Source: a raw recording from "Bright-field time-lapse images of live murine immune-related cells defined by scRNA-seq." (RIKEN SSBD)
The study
The depositors filmed single live mouse cells in bright field, then isolated each with an automated cell picker and profiled it by single-cell RNA sequencing, which gave its type. One set covers three cell lines (T cell, leukemia, hematopoietic progenitor); the other covers primary peripheral blood mononuclear cells (CD4+ T, CD8+ T and B cells).

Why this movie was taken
It is one of many recordings pairing a cell's appearance over time with its sequencing-based type. This cell, from the blood set, was typed as CD8+ T. No treatment, stimulus or control is recorded; medium, temperature and substrate are unknown. Single panel, greyscale transmitted light, one focal plane, 20x objective (Nikon Ti2-E). There is no fluorescent marker; brightness is optical contrast and depends on focus. 30 frames, 1 min apart, 0 to 29 min. The field is a 32 x 32 µm crop, enlarged 4x from 100 x 100 pixels (0.08 µm per pixel as shown), so fine detail is limited. Contrast is fixed; no frames were dropped or averaged. The crop appears to be re-centred on the cell each frame (inferred), so travel across the dish cannot be read.

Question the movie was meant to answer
What do the shape, outline and internal texture of this cell look like over about half an hour, and do they change?

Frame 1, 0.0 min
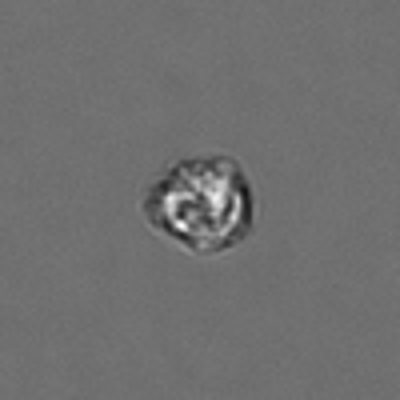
This is a single mouse CD8+ T cell from blood, identified by its later RNA profile rather than by its appearance. In such a lymphocyte a large nucleus packed with heterochromatin fills most of the volume. A thin rim of cytoplasm holds mitochondria and a few vesicles, and an actomyosin cortex beneath the membrane sets the outline. A circulating T cell patrols for antigen on MHC class I. In other work, resting T cells are nearly round with short microvilli, while chemokine or adhesive cues polarise them into a leading edge and a trailing uropod. With no recorded stimulus, the movie probes whether this cell's cortex and interior remodel on their own within half an hour.

At the start the cell is compact, about 8 to 9 µm across, and intact, with a continuous boundary. It is not perfectly round: one flank bulges into a blunt, low-contrast lobe that looks poor in organelles, which could be a small protrusion, a bleb or an early uropod; one frame cannot decide. The curved bright band inside probably follows the nuclear edge, and the coarse patches within it may be chromatin clumps or overlying organelles, since bright-field contrast here depends on focus. No neighbour touches it, so cell contact is not shaping it.

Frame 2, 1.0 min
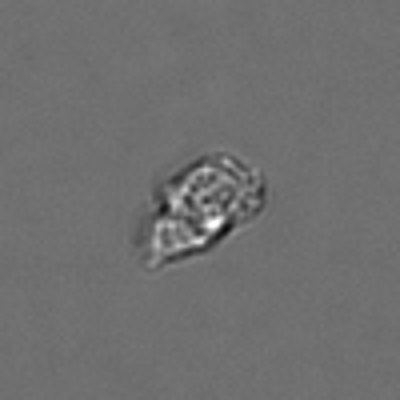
The CD8+ T cell has gone from nearly round to clearly polarised within one minute, and it has also moved. It is now about 12 µm long and narrower across, with a broad rounded end and a tapered end drawn into a fine tip. A notch in one flank separates the tapered part from the body. Judged against the faint fixed background, the cell shifted about 4.5 µm, with the taper pointing within about 35° of that direction. In migrating T cells, Rac-driven actin polymerisation extends the front while Rho signalling and myosin II contract the rear (PMC2808253). By shape alone the taper resembles a uropod, but a uropod should trail, so it is more likely a process reaching forward, unless the medium is carrying the cell. The taper arose on the side of the earlier lobe, and its textured contents suggest that organelles fill it, which makes a simple bleb less likely.

The nucleus probably occupies the wide body. Its bright band has given way to finer texture, consistent with flattening or a focus shift. An already elongated cell tipping over could also explain part of the change.

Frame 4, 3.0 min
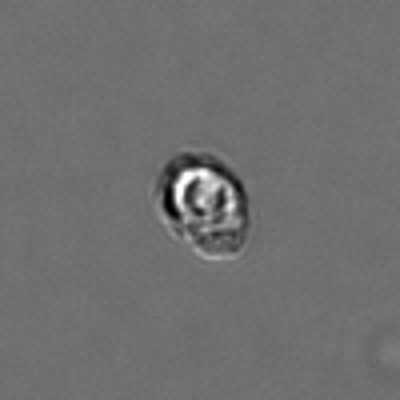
The CD8+ T cell has pulled its polarised shape back in, so the elongation was reversible within about two minutes. At 2 min it was still about 11 to 12 µm long, bent, with a narrow process, and it had just moved about 9 µm in the direction that process pointed. By 3 min it is about 9 µm long and 7 µm wide and has slipped about 3 µm back the other way. The strong bright ring and dark rim suggest that the body has rounded up and thickened, refracting more light, though a focus shift could contribute. Cortical myosin II contraction probably drove the rounding, perhaps as adhesion weakened and the forward process lost its grip.

The cell has not lost its asymmetry. Its small end swung by roughly 60° and now forms a blunt, broad, low-contrast lobe beside the body, presumably thin cytoplasm largely excluding the nucleus. Turning of the whole cell or regrowth of the lobe could explain this.

The thin, square-ended process at 2 min led the movement, as an actin-rich front would. The lobe at 3 min faces away from the last short backward step, so it may be what remains of that front rather than a new rear. A current in the medium could also have moved the cell.

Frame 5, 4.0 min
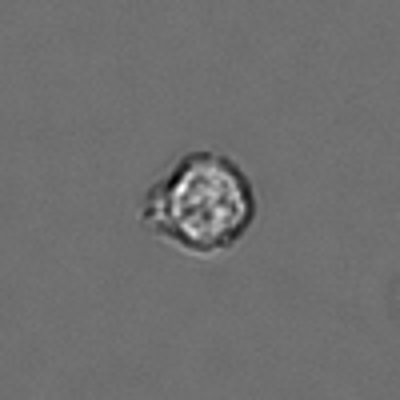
The CD8+ T cell has nearly finished rounding its main body, now about 7 to 8 µm across, while its one protrusion has moved to another flank and its travel has nearly reversed again, with a step of about 5 µm. The broad lobe of 3 min is gone, leaving a smoothly curved edge with at most a small knob nearby. A smaller, tapered projection reaches about 2 µm from the body, roughly 100° around the outline. Retraction of the lobe by cortical myosin II, with new actin growth elsewhere, would explain this. Rolling of a loosely attached cell is as plausible, since the interior offers no landmark to track.

The projection contains distinct granular contrast, perhaps vesicles or folded membrane, so it is not a clear bleb. It lies to the side of the latest movement rather than behind it, which does not favour a uropod; a retracting remnant or a new side protrusion fits as well. The cell has not held a stable front-rear axis or a steady direction so far.

The interior has changed from a strong ring to even mottling, probably clumped chromatin with overlying organelles. One minute is short for chromatin reorganisation, so a changed orientation or focus is likelier.

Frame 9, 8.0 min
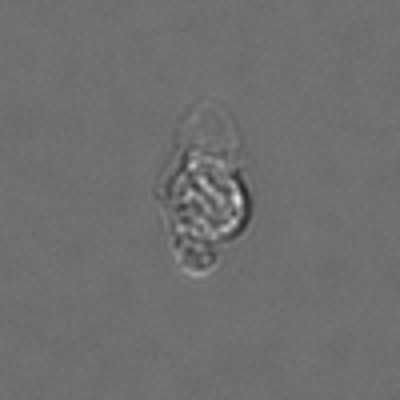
The CD8+ T cell is alternating between extended and compact shapes, and it now shows its clearest front-rear layout so far. It stretched to about 11 to 12 µm at 5 min, with its long axis lying along a step of about 7 µm, and was compact at 6 and 7 min, when it moved only 1 to 3 µm per minute. By 8 min it reaches about 14 µm, so the rounding at 4 min was a pause rather than an endpoint.

A smooth lobe about 4 µm long, nearly free of granules, extends from one end, while a granular knob sits opposite, with the nucleus probably in between. In the last minute the cell moved about 4 µm almost exactly the way the lobe points, so the lobe leads and the knob trails. This fits a thin actin-rich lamellipod that excludes organelles and a uropod packed with them, squeezed by myosin II. The lobe could instead be a large leading bleb. The cell reached this direction by turning away from its earlier course, which argues against a steady current carrying it, although flow in the medium cannot be excluded.

The interior shows oblique bands, possibly nuclear folds or chromatin ridges as the body flattens, though focus may contribute.

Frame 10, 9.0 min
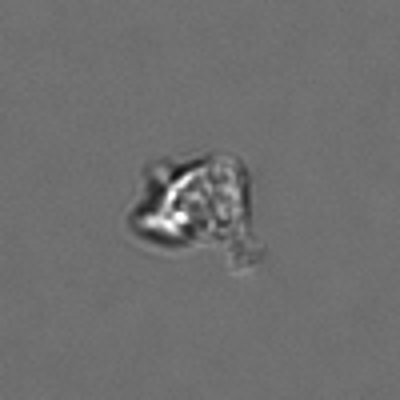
The CD8+ T cell has lost the smooth front of 8 min within one minute but has kept its rear. The granule-poor lobe, about 4 µm long, is gone, and the body, now roughly 10 by 7 µm, bulges into a thick wedge about a quarter turn around from where the lobe was, with a small bud beside it. Local actin disassembly and myosin II contraction could have withdrawn the lobe while cytoplasm was pushed out elsewhere. The wedge's strong contrast suggests thick, raised cytoplasm rather than a flat lamellipod, though defocus could contribute.

A granular tail about 3 µm long remains, thinner than the earlier knob and joined by a narrow neck. The cell moved about 4.5 µm in this minute, and the tail points almost exactly away from that movement, as a uropod being stretched or retracted would. If it is the earlier knob, it shifted about 50° around the outline as the cell began to turn, so rigid rolling alone does not explain the change; the cortex must also have remodelled. The wedge lies to one side of the movement, on its forward half, and may be a new, pressure-driven front.

The nucleus probably lies behind the curved bright edge, but the mottled interior cannot confirm this.

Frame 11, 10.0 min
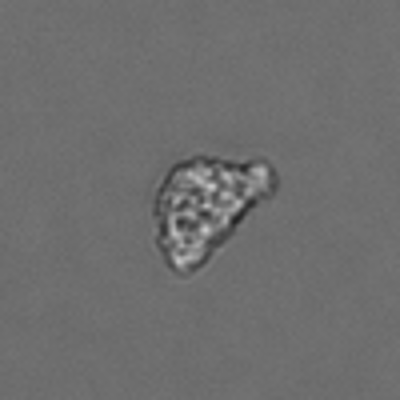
The CD8+ T cell has pulled its raised wedge and bud back in and is now a smoother, flatter teardrop, about 11 µm long and 6 to 7 µm wide. The wedge's strong contrast has given way to an even, thin dark rim and uniform mottling. This suggests that the thick cytoplasm has spread back into the body and most of the cell lies in one plane, although a focus shift could mimic part of this.

The thin-necked tail is no longer there; a broader knob about 2.5 µm across sits roughly 80° around the outline, and a blunt tip lies where the outline was smooth. Over the same minute the cell moved almost 5 µm, and its direction of travel turned by about the same 80°. The knob therefore still points almost exactly backwards, which makes it more likely to be the same uropod-like rear swung round as the cell steered. Retraction and regrowth at a new rear would look similar.

Granular texture reaches both ends, so no organelle-free lamellipod marks the front, but the blunt tip lies on the leading side. The nucleus has no distinct edge in the mottling.

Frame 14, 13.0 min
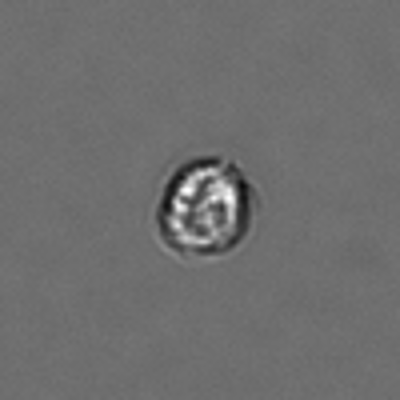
The CD8+ T cell has gone through another compact-extended-compact cycle and has started to travel fast. It had drawn in its knob and tip by 11 min and moved only about 1 µm in that minute. By 12 min it had stretched to about 11 by 7 µm along a new, nearly opposite course and covered about 10.5 µm, its broad, notched end leading. It then rounded within a minute, to about 8 µm across with no clear projection, yet still moved about 9 µm. Cortical myosin II tension probably outpaced actin-driven extension as adhesion loosened.

Naive human T cells on ICAM-1 alternate between adherent crawling at about 14 µm/min and slower unattached swimming at about 6 µm/min (PMC10562802), so these speeds are within reach of active movement. Nearly round T cells in this dataset also drift at about 7 to 9 µm/min, however, so flow may carry a loosened cell.

The smaller footprint, thick dark rim and bright inner ring fit a taller, more refractive body, as at 3 min, with focus possibly adding to it. A faint sliver along one flank may be residual thin lamella, and the small gap in the rim is probably a fold, since nothing bulges or leaks there.

At 12 min nested arcs lay near the notched end, perhaps the edge of a displaced nucleus. The coarse clumps now suggest chromatin, but cannot be told from overlying organelles.

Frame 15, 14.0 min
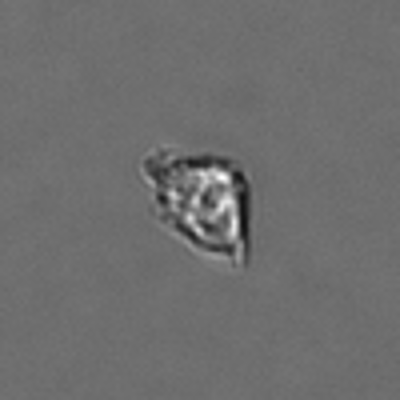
The CD8+ T cell has broken its roundness within a minute while travelling about 16 µm, its longest step so far, and is stretched along its path, about 12 µm tip to tip with a body about 7 µm wide. A granular, ragged knob about 2 µm across has emerged at one corner and points almost exactly backwards, resembling the trailing knobs seen earlier. This fits a uropod, or a patch of membrane dragging on the dish behind a cell carried by flow.

A narrow spike of 1.5 to 2 µm leaves the opposite, leading corner, in line with a flank that has become almost straight. Retraction fibres normally trail, so a spike pointing along the movement is unlikely to be one. A forward filopodium that has gripped the substrate could pull the flank taut, and a folded lamella seen edge-on would look similar.

The gap in the dark rim persists at nearly the same place. If it is the same fold, the cell has turned little despite travelling so far, which favours cortical remodelling over tipping or rolling here.

The bright inner band now encloses mainly the wider part, where the nucleus probably sits, while finer granules lie toward the knob. The spike end is therefore the front by movement, although it has no flat lamellipod.

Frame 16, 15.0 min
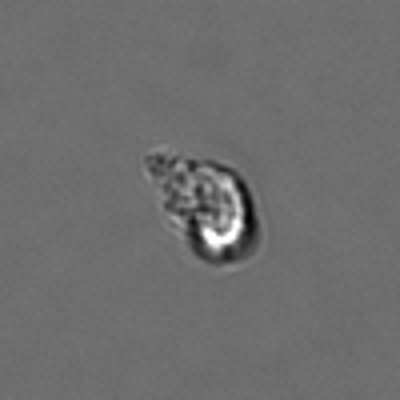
The CD8+ T cell has kept its granular knob but rebuilt the opposite end, giving it a simpler long axis, about 12 µm long, and has slowed to about 4 µm in the minute. The spike is gone and the straight flank has bowed into a broad, rounded end. That end faces the way the cell moved, while the knob still points almost exactly backwards, so the layout is front-rear by movement as well as by shape. Cytoplasm pushed forward, filling the leading end as a spike or folded lamella there was absorbed, would explain the change; slackening of a forward attachment as the cell advanced toward it remains possible.

The rounded end now has a strong bright crescent and a wide dark margin, whereas the knob side is finely granular with a faint rim. This suggests thick, raised cytoplasm, probably with part of the nucleus, at the front and a thinner, flatter region at the rear, though tilt or focus could exaggerate the contrast. Myosin II squeezing near the knob could drive contents that way.

The knob's persistence behind the moving cell fits a uropod. The front does not look like a flat lamellipod, so it may be driven more by pressure than by a thin actin sheet. The rim gap has closed, consistent with a transient fold.

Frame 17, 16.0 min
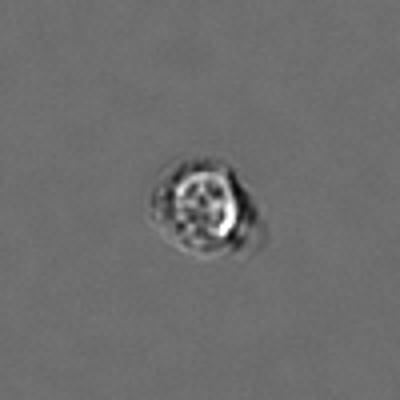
The CD8+ T cell has collapsed its long axis within a minute, shrinking from about 12 µm long to a compact body about 8 to 9 µm across, and has slowed to about 2 µm in that minute. Both ends withdrew as it slowed, which fits cortical myosin II contraction with loss of the front, although the cell tipping up onto one end would also shorten its outline.

The rounding is less complete than at 13 min. A low granular bump remains on the trailing side, about 45° around from the former knob, and may be that uropod-like structure mostly drawn in. On the leading side, where the rounded end was, the thick margin has given way to a faint, thin lobe with a few dark granules at its base, perhaps residual lamella or the start of a new one. A weak front-rear polarity therefore survives the collapse.

A nearly closed bright ring about 5 µm wide now surrounds several dark clumps. This is the most nucleus-like view in recent frames: the ring could follow the nuclear edge and the clumps could be heterochromatin, which forms large chromocentres in mouse cells. Refraction by a rounded body could produce a similar ring.

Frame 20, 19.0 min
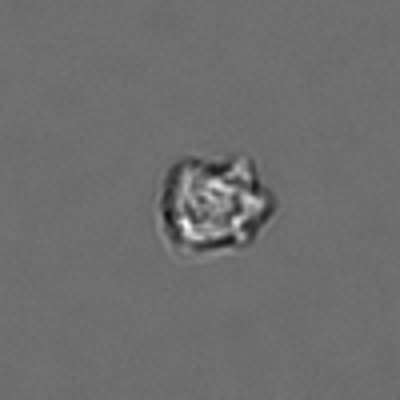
The CD8+ T cell has gone through another brief polarised phase while almost stalled, moving only about 2 µm per minute, and now pushes out in several directions at once. By 17 min it was a cone about 9 µm long, with nearly straight flanks converging on a tip where the granular bump had been. That continuity allows a uropod-like structure drawn out again and perhaps tethered, but the tip lay to the side of the slow movement rather than behind it, so a rear is not certain. The faint lobe on the other side had gone, so it was probably residual lamella. By 18 min the tip had withdrawn and the cell was nearly round, about 8 µm across, consistent with myosin II contraction.

Within the next minute two blunt peaks, each about 1 to 1.5 µm high, rose roughly opposite the former tip, with a notch between them and a dented flank beside one. They face the way the cell last edged forward, so competing actin-rich protrusions or ruffles at a new front would fit, as would cortex folding during contraction. The thick margin has moved to the flank opposite these peaks, so rolling may contribute. The interior's fine oblique streaks could be surface folds overlying the nucleus, and hide its edge.

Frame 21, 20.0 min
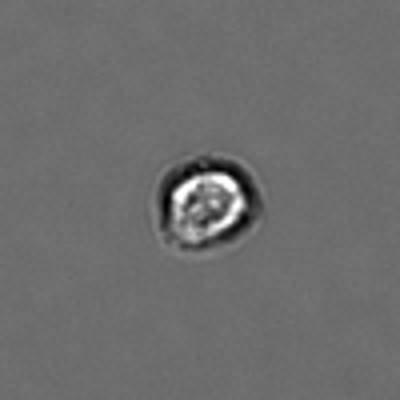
The CD8+ T cell has withdrawn its competing protrusions within a minute and rounded up again, to about 8.5 by 7.5 µm, while moving about 6 µm after several nearly stationary minutes. Both peaks, the notch between them and the dented flank have merged into a smooth curve. Local actin disassembly with cortical myosin II tension would explain this. The cell left at about 45° to one peak and 90° to the other, so neither peak matured into a lasting front; loosened adhesion and drift could also account for the step. A low, faint corner remains near one former peak. If it is that peak's remnant, the cell has turned little, which favours retraction over rolling.

The broad dark rim and strong bright ring suggest a taller, more refractive body, as at 3 and 13 min, though a focus shift could add to them. The oblique streaks disappeared along with the peaks, which supports the reading of surface folds rather than nuclear structure. The ring, about 5.5 to 6 µm wide, encloses coarse clumps that may be chromatin, but refraction alone could make it. It weakens beside a small rim gap, probably a fold or slight protrusion, with no sign of leakage.

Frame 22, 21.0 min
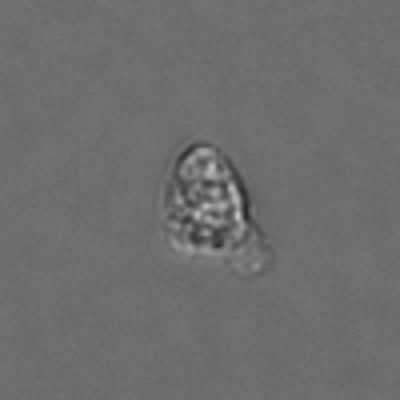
The CD8+ T cell has left its rounded state within a minute and polarised again almost without moving, now about 11 to 12 µm from its smooth, rounded end to the tip of a new side lobe. Its displacement was only about half a micrometre, so it spread where it lay, perhaps because it had gripped the substrate. The body is about 9 by 7 µm. The lobe, roughly 3 µm long, leaves one corner of the broad end and is pale and nearly free of granules apart from one or two spots. New actin growth into a thin, organelle-poor protrusion would explain it, as would a bleb. It lies about 45 to 60° around from the faint corner of 20 min, so regrowth there after some turning is possible.

The thick dark rim and strong ring have collapsed into fine mottling, suggesting that the body flattened as it spread, with focus perhaps contributing. Losing the ring this quickly favours refraction over a nuclear edge as its main cause. Dark granules, perhaps mitochondria or vesicles, now lie in the broad end near the lobe. Organelles often gather in a uropod, but the lobe itself is pale, and with so little movement the front remains uncertain.

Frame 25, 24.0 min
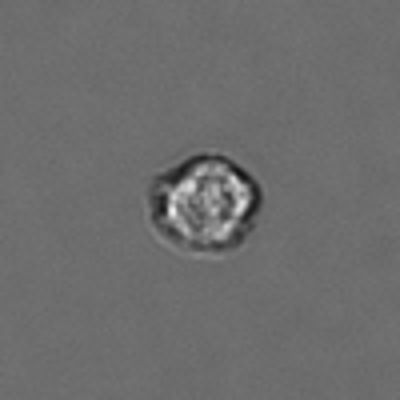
The CD8+ T cell has withdrawn its pale lobe and stayed compact from 22 to 24 min, while its cortex kept changing and it began to move again. By 22 min it was an angular body about 8 µm across; cortical myosin II contraction could have drawn in both lobe and long axis, or the cell may have tipped. It moved about 4 µm in that minute, at roughly 60° to the lobe, so the lobe did not clearly lead. At 23 min a notch and crossing streaks appeared, probably furrows or ruffles in a slack, folded membrane. A minute later they are gone and the cell is smoother, about 9 by 8 µm, as if the cortex had tightened again, and it has travelled about 7 µm. A low corner on one flank and a small irregularity opposite could be protrusion remnants or starts.

The bright ring was present at 22 min, absent at 23 and is back now, although the footprint changed only a little. My 21-min inference that ring loss reflects flattening is therefore weaker: surface folding, rolling or focus can also remove it. The clumps inside the ring may be chromatin, but it is not a reliable nuclear edge.

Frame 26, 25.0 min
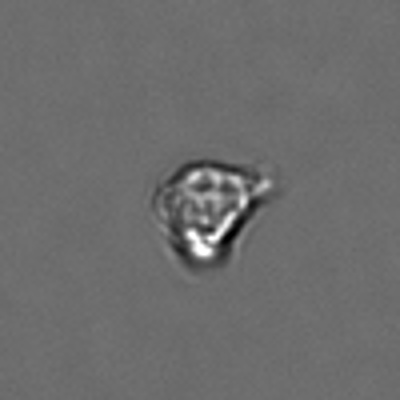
The CD8+ T cell has broken out of its compact phase within a minute, travelling about 15 µm and pushing out two different projections about a quarter turn or more apart. A thick, blunt bulge makes the body about 9 µm long and lies about 40° from the direction of travel, on the leading side. Its very strong, blurred contrast suggests raised cytoplasm, as in the wedge at 9 min, perhaps pressed forward by cortical myosin II or lifted off the substrate; a bleb or defocus could contribute.

A narrow spike about 2 µm long leaves close to the low corner of 24 min, so that corner may have been a protrusion starting. The flank between spike and bulge is nearly straight, repeating the 14-min pairing. The spike points across the movement rather than behind it, however, and a tether fixed to the dish should have swung to the rear of a cell that moved this far. A side protrusion or a folded lamella seen edge-on is therefore likelier than a retraction fibre, unless it attached only moments ago.

The flank opposite the spike has a faint, thin margin, perhaps flattened cytoplasm. The bright ring is broken up around several dark clumps, so the nuclear edge is still unclear. The speed is within the range of crawling T cells, but flow may have helped a loosely attached cell along.

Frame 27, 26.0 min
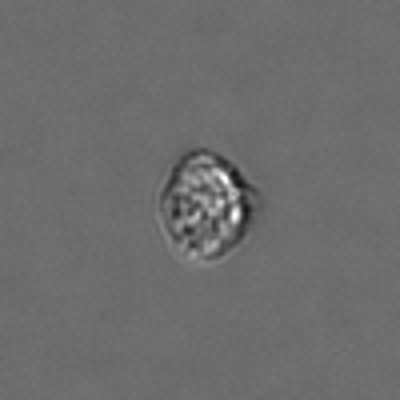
The CD8+ T cell has absorbed its raised bulge and most of its spike within a minute, becoming a smooth oval about 9 by 7 µm, and has moved about 8 µm further along nearly the same course. The length hardly changed, so this looks less like overall contraction than cytoplasm spreading back into the body. The bulge's very strong contrast has given way to a faint, thin edge, as when the 9-min wedge flattened, although a focus shift could contribute.

A faint point of about 1 µm remains almost where the spike was on the outline, which suggests that the cell turned little and the spike itself shrank. It has travelled with the cell instead of being left behind or swung to the rear, so it does not behave like a tether fixed to the dish; a withdrawing side protrusion or membrane fold fits better. The taut flank beside it has bowed outward at the same time, as at 15 min, and withdrawal of the bulge alone could relax that flank.

The broken ring is now uniform mottling, with small dark granules mainly opposite the spike remnant. They may be mitochondria, vesicles or chromatin clumps; the nuclear edge is not distinguishable.

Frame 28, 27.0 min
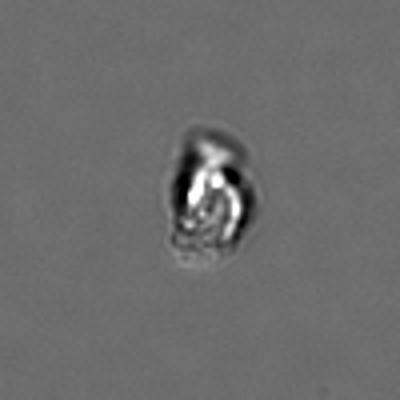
The CD8+ T cell has polarised again within a minute, stretching from about 9 to 11 to 12 µm, with two ends that now look very different, and has moved about 4.5 µm. One end bears a thick, blurred lobe about 2.5 to 3 µm long, set off by a waist with very strong contrast. This suggests cytoplasm raised out of the focal plane, as at 9 and 25 min. The opposite end has spread into a pale, finely wrinkled margin 1.5 to 2 µm deep, near the faint thin edge of 26 min. The cell moved toward this margin, which lies within about 25° of its course, as an actin-rich leading lamella would, and the blurred lobe trails almost directly behind.

Uropods of effector T cells are often detached from ICAM-1 substrates behind the adherent front (PMC8058417), so the blurred lobe may be a lifted uropod squeezed by myosin II. A bleb or whole-cell tilt remains possible. The raised bulges at 9 and 25 min lay toward the leading half of the cell, so they were probably pushed-out cytoplasm rather than the same structure.

The spike remnant is gone. Bright bands flank the body, but refraction at its steep sides could produce them, so they do not locate the nucleus.

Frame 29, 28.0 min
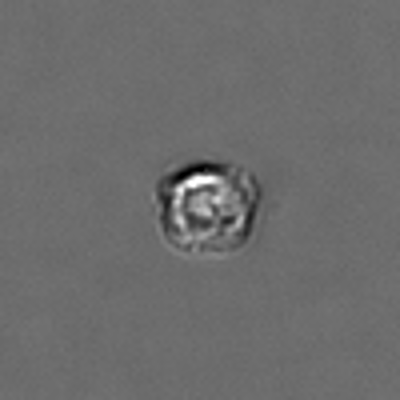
The CD8+ T cell has collapsed its polarised shape within a minute, shortening from 11 to 12 µm to a compact, slightly angular body about 8 µm across, while travelling about 15 µm in the direction its pale margin faced. The blurred lobe and its waist are gone, and the pale margin has shrunk to a thin, smooth rim. Contraction of a trailing uropod by cortical myosin II as the body moved on would draw in the rear, though tipping onto one end would look similar. The cell may have crawled this far before rounding, or rounded early and drifted with the medium; one frame a minute cannot separate these. If the lobe was a lifted uropod, it was brief.

A thick dark edge and bright crescent now cap the side where the lobe was, which is still the trailing side. This suggests that its cytoplasm was absorbed there and that the cell turned little. Two low corners flank this cap, one finely granular, perhaps folded membrane left by the retraction.

The bright bands along the flanks have weakened as the cell shortened, supporting refraction as their cause. Dark clumps and arcs in the centre may be chromatin, but overlying organelles or folds remain possible.

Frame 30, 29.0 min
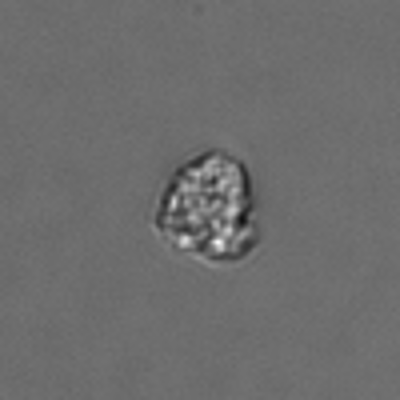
The CD8+ T cell leaves its compact state once more, becoming a blunt cone about 9 by 7.5 µm with a small side lobe, after another long step of about 16 to 17 µm on nearly the same course. The capped, trailing side has risen into a rounded peak, while toward the leading end a lobe about 2 µm wide, set off by a notch, has formed beside the former thin rim. New actin growth or cytoplasm pressed out by cortical myosin II could produce the lobe; a small bleb is possible, and tipping may contribute to the overall shape.

The thick cap, bright crescent and central arcs have given way to fine granules, suggesting a flatter body or altered focus. This quick loss weakens my 28-min suggestion that the arcs are chromatin. Two bright spots near the lobed end could be vesicles or membrane folds.

The cell ends intact, having reshaped repeatedly without keeping a lasting front-rear axis, and having moved about 120 µm overall in slow and fast bouts. That suggests an active cortex with intermittent adhesion. Part of the movement is probably active, since it turned several times and briefly formed fronts that led and knobs that trailed, but flow probably added to it, and activation cannot be inferred.

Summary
A CD8+ T cell holds a large nucleus inside thin cytoplasm, and its actomyosin cortex sets the outline. In other work, actin growth extends T cells while myosin II contracts them; neither was labelled here. This cell switched irregularly between compact and extended shapes. It began about 8 to 9 µm across, elongated to about 12 µm at 1 min, and was compact by 3 to 4 min. At 8 min it had its clearest axis, about 14 µm long with a smooth lobe opposite a granular knob, but by 9 min it had a raised wedge and a narrow-necked tail. It was nearly round at 13 and 18 min, extended at 14 to 15, and briefly two-peaked at 19. After extending again at 21 min, it stayed compact through 22 to 24, polarised at 27, contracted at 28 and ended as an intact blunt cone with a side lobe.

Against the faint fixed background the cell also moved, about 120 µm overall. It wandered and turned until 11 min, ran at about 12 µm/min until 14, slowed to about 3 µm/min until 23, and then ran at about 11 µm/min. Cortical remodelling probably drove the shapes, with rolling or tipping contributing; crawling and drift in the medium may both have moved the cell.

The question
The movie answers the outline part clearly: the shape changes repeatedly, often within one minute. The cell ranges from nearly round (13, 18, 20 min) to elongated (1, 8, 15, 27 min), with lobes, knobs, tails and spikes, and no front-rear axis lasts more than a few minutes. The frames at 0, 9, 16, 24 and 29 min show this range.

It answers the texture part only partly. The texture alternates between ring-like with coarse clumps (16, 24 min) and finely granular (10, 29 min), but refraction, focus and orientation could cause this, so nuclear change is not shown. One cell, without controls, cannot show that these features are typical of CD8+ T cells, or establish activation. In the same dataset another CD8+ T cell stays round for many minutes between brief extensions, and a third keeps a long polarised shape, so behaviour varies between cells of this type.

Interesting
1. The cell alternates slow and fast bouts of travel, and can be compact in either. Naive human T cells adhere to ICAM-1 only intermittently, crawling at about 14 µm/min when attached and swimming at about 6 µm/min when not (PMC10562802). Intermittent adhesion could explain the bouts here. I am confident of the displacement but not its cause, because nearly round T cells in other recordings are carried along in a similar direction at about 7 to 9 µm/min. Track inert beads beside the cells to measure flow, and use interference reflection microscopy on ICAM-1 and on a non-adhesive surface.

2. A granular knob or tail recurs at 8 to 10 and 14 to 15 min, and each time it points within about 20° of directly backwards from the latest movement; between 9 and 10 min it swings about 80° as the course turns by the same amount. It is probably a short-lived uropod, with moderate confidence, though a membrane patch dragging behind a drifting cell would trail too. T cells without microtubules form uropod-like protrusions that also appear only transiently (PMC2808253). Label ERM proteins, CD44 and microtubules, and image every few seconds to see whether one structure persists.

3. A narrow spike twice accompanied a straight flank (14, 25 min), which bowed outward as the spike shrank or vanished (15, 26 min). The spikes pointed along or across the movement, never behind it, and the second travelled about 8 µm with the cell, so a retraction fibre is unlikely. A forward or side filopodium, or a folded lamella, fits better; confidence is low with two cases. Use a membrane dye with an F-actin label at higher magnification.

